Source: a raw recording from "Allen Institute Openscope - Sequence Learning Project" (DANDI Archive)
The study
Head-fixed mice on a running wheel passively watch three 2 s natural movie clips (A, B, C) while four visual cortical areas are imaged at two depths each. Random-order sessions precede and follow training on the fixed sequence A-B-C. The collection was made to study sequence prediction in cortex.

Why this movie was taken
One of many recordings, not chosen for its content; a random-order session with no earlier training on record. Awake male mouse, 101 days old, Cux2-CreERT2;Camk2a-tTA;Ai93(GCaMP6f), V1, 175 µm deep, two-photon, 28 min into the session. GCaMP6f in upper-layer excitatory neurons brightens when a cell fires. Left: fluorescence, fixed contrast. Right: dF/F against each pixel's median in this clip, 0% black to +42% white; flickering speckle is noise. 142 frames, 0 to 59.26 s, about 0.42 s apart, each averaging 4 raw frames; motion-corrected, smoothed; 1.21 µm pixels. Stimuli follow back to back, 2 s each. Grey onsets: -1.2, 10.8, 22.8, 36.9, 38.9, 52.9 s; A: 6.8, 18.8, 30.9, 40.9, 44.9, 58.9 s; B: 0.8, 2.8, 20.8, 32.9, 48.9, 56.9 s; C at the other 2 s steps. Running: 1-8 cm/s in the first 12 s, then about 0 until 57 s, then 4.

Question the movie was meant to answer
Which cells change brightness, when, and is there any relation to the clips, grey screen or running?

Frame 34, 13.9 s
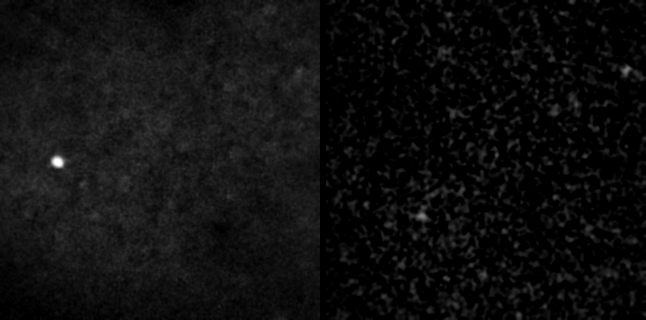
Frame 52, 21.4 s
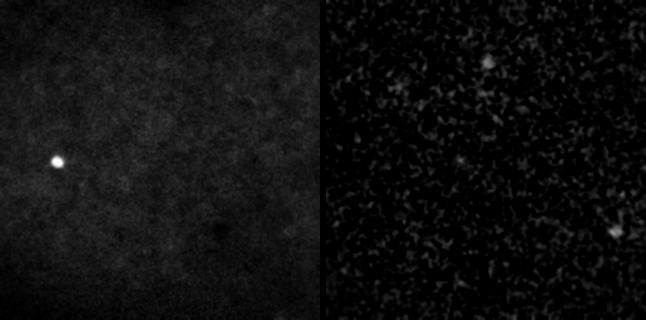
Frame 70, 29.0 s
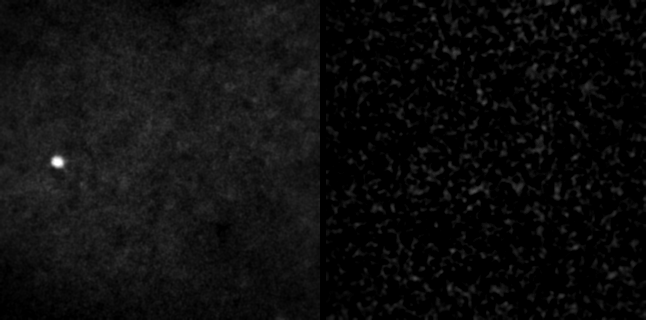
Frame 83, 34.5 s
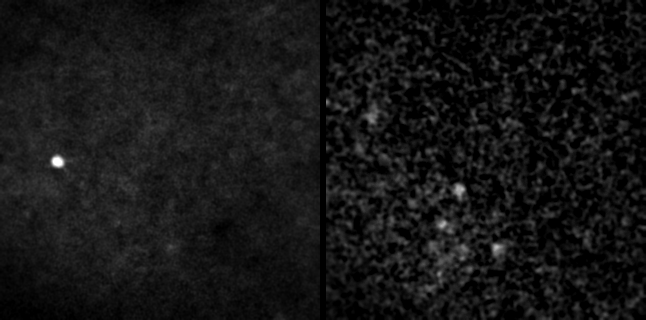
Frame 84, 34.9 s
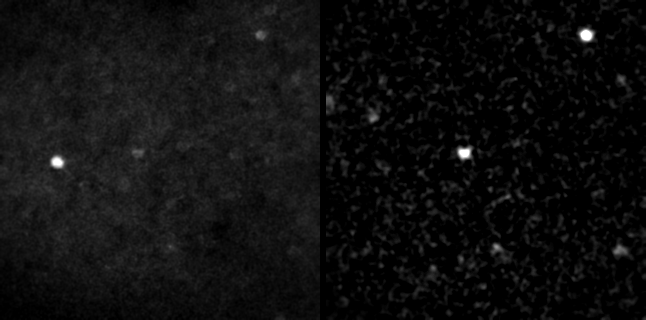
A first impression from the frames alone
An uncounted second late-C neuron keeps marking the end of C while the first one lapses. Seen: a soma at one place rises at 6.7, 16.8, 18.5, 26.9, 48.8 and 56.7 s, each 1.7-2.1 s after a C began, in running and still periods. That is about six of thirteen Cs, most of them weak. It was active at 26.9 and 48.8 s, when the mid-field late-C neuron was silent. It is also weakly raised at 58.8-59.3 s, at the end of B. The summary counted only the mid-field cell. Inference: the end of C may stay represented by different cells on different trials.

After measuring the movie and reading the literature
A second V1 cell marks clip C's end
In one mouse's visual cortex, a second cell brightened near the end of film clip C on 9 of 13 showings, and there is no sign that it takes over when the first such cell stays silent.

The decisive test of the inference went against it. If one cell covered for the other, their hits would be negatively related. Over thirteen Cs they respond together seven times, the edge cell alone twice, the mid-field cell never alone, neither four times. Every estimate of their relation is positive, although its significance depends on threshold and weakens when whole-field brightness is removed (partial rho 0.46, p 0.13 by peak; 0.62, p 0.03 by sum). Thirteen trials cannot secure shared gain, but they give no support for turn-taking.

The observation itself holds, and was undercounted. A soma near the lower-left edge of this V1 field brightens late in 9 of 13 Cs, against 0 of 5 As, 1 of 6 Bs and 0 of 5 grey screens. All event images centre within a few pixels. The selectivity survives changes of region and threshold, with 6-10 of 13 Cs, and removal of the large last event, 8 of 12 against 0 of 15. It appears in running and still periods. One trial quoted as the mid-field cell's silence, the C from 46.9 s, is wrong: that cell fired one frame later.

What is seen is clip-locked brightening of one cell at the end of C. What is untested is the cause. A feature in C's last moments is likeliest, but with 0.42 s averaged frames I cannot separate it from C's offset. A and grey ends evoke nothing. Edge-cell size also follows whole-field brightness (rho 0.65; 0.56, p 0.06, without the last C), and both the largest response and the one late-B response come around the return of running, which hints at arousal; no pupil or gaze data are available.

Sites selective for the late part of a clip exceed a shuffle null in four of five other movies, one only marginally, and are absent in one, so the kind of response is not special. In the same field six days later this cell shows 1 of 9 late Cs. A late-B cell is recovered in both sessions, so registration works, but a small depth difference leaves the meaning open.

Averaging and excerpting limit timing and sample size; they treat all clips alike and could not create the C preference.

No source paper was found. The nearest opened paper, PMC7018721, already reports V1 cells with similar features active on different trials; PMC8397750 reports brief, gain-variable movie-locked episodes. What remains new is one more cell of a known kind.

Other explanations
1. Offset or image change rather than a feature inside C: about 20%, not separable here. For: response frames are labelled 1.69-2.27 s after onset, straddling the switch, and the frame time convention is unknown; what follows varies (A, B, grey, C). Against: A and grey ends give 0 of 10, B ends 1 of 6; frames at 1.69-1.85 s already rise on 4 Cs.
2. Active compensation between the cells: about 4%. It predicts negative dependence; all estimates are positive. Edge-only responses occur on 2 of 13 Cs at 3 z, 3 at 3.5 z; neither cell responds on 4 of 13.
3. Noise, mixed cells, motion or neuropil: about 3%. Single-place, asymmetric, clip-locked, shifts at most 0.3 px, robust to ring size. Against this dismissal: edge-cell size correlates with whole-field brightness (rho 0.65, p 0.015; 0.56, p 0.06 without the last C).
4. Running or arousal alone: about 3%; most hits are at zero speed. A gain effect remains possible.

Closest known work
Nearest: PMC7018721 (opened passages). Mouse V1, two-photon: cells with partly similar features were active on different trials, and nine overlapping cells together represent part of an image in most trials (Fig. 6e, by text and caption). Same idea as the inference; differs in static images, many cells and a decoder.
PMC8397750 (opened passages): brief, precisely timed, gain-variable episodes in V1 to repeated natural movies, shared across cells. Same response kind; differs in continuous repeats over weeks.
PMC10619982 (opened passages): movie-fields in 97% of thalamo-cortical neurons, intact when still or running; one long movie.
PMC4534383 (opened passages): V1 trial variability is largely shared; gratings and plaids, electrophysiology.
Left as new: only this individual cell and its count.

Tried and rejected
Noise, mixed cells, motion: rejected. One large event carrying the result: rejected. Region and threshold choice: hits range 6-10 of 13, selectivity unchanged. Compensation: came out against the claim. Shuffle null for the site scan: 0.02-0.12 sites expected per movie, observed 4 here and 3, 0, 5, 3, 1 elsewhere; in the two fixed-order sessions shuffling is only approximate.
Following cells into training: fields register (correlation 0.75, shift 2, -5 px). A late-B cell is recovered in both (5 of 5 here by peak z 6.6-68.5; 9 of 10 in training), but edge gives 1 of 9 and mid 0 of 9 late Cs. Nominal depth differs by 5 um, so loss of response and loss of focus cannot be separated. The two late-C sites in training respond weakly or rarely here.
Could processing have made it? Four-frame averaging and excerpting blur timing and limit the sample to 13 Cs; the clip-median baseline and smoothing are the same for all clips and cannot create C selectivity. Not runnable: pupil or eye gaze, raw 10 Hz timing, rest of the session.

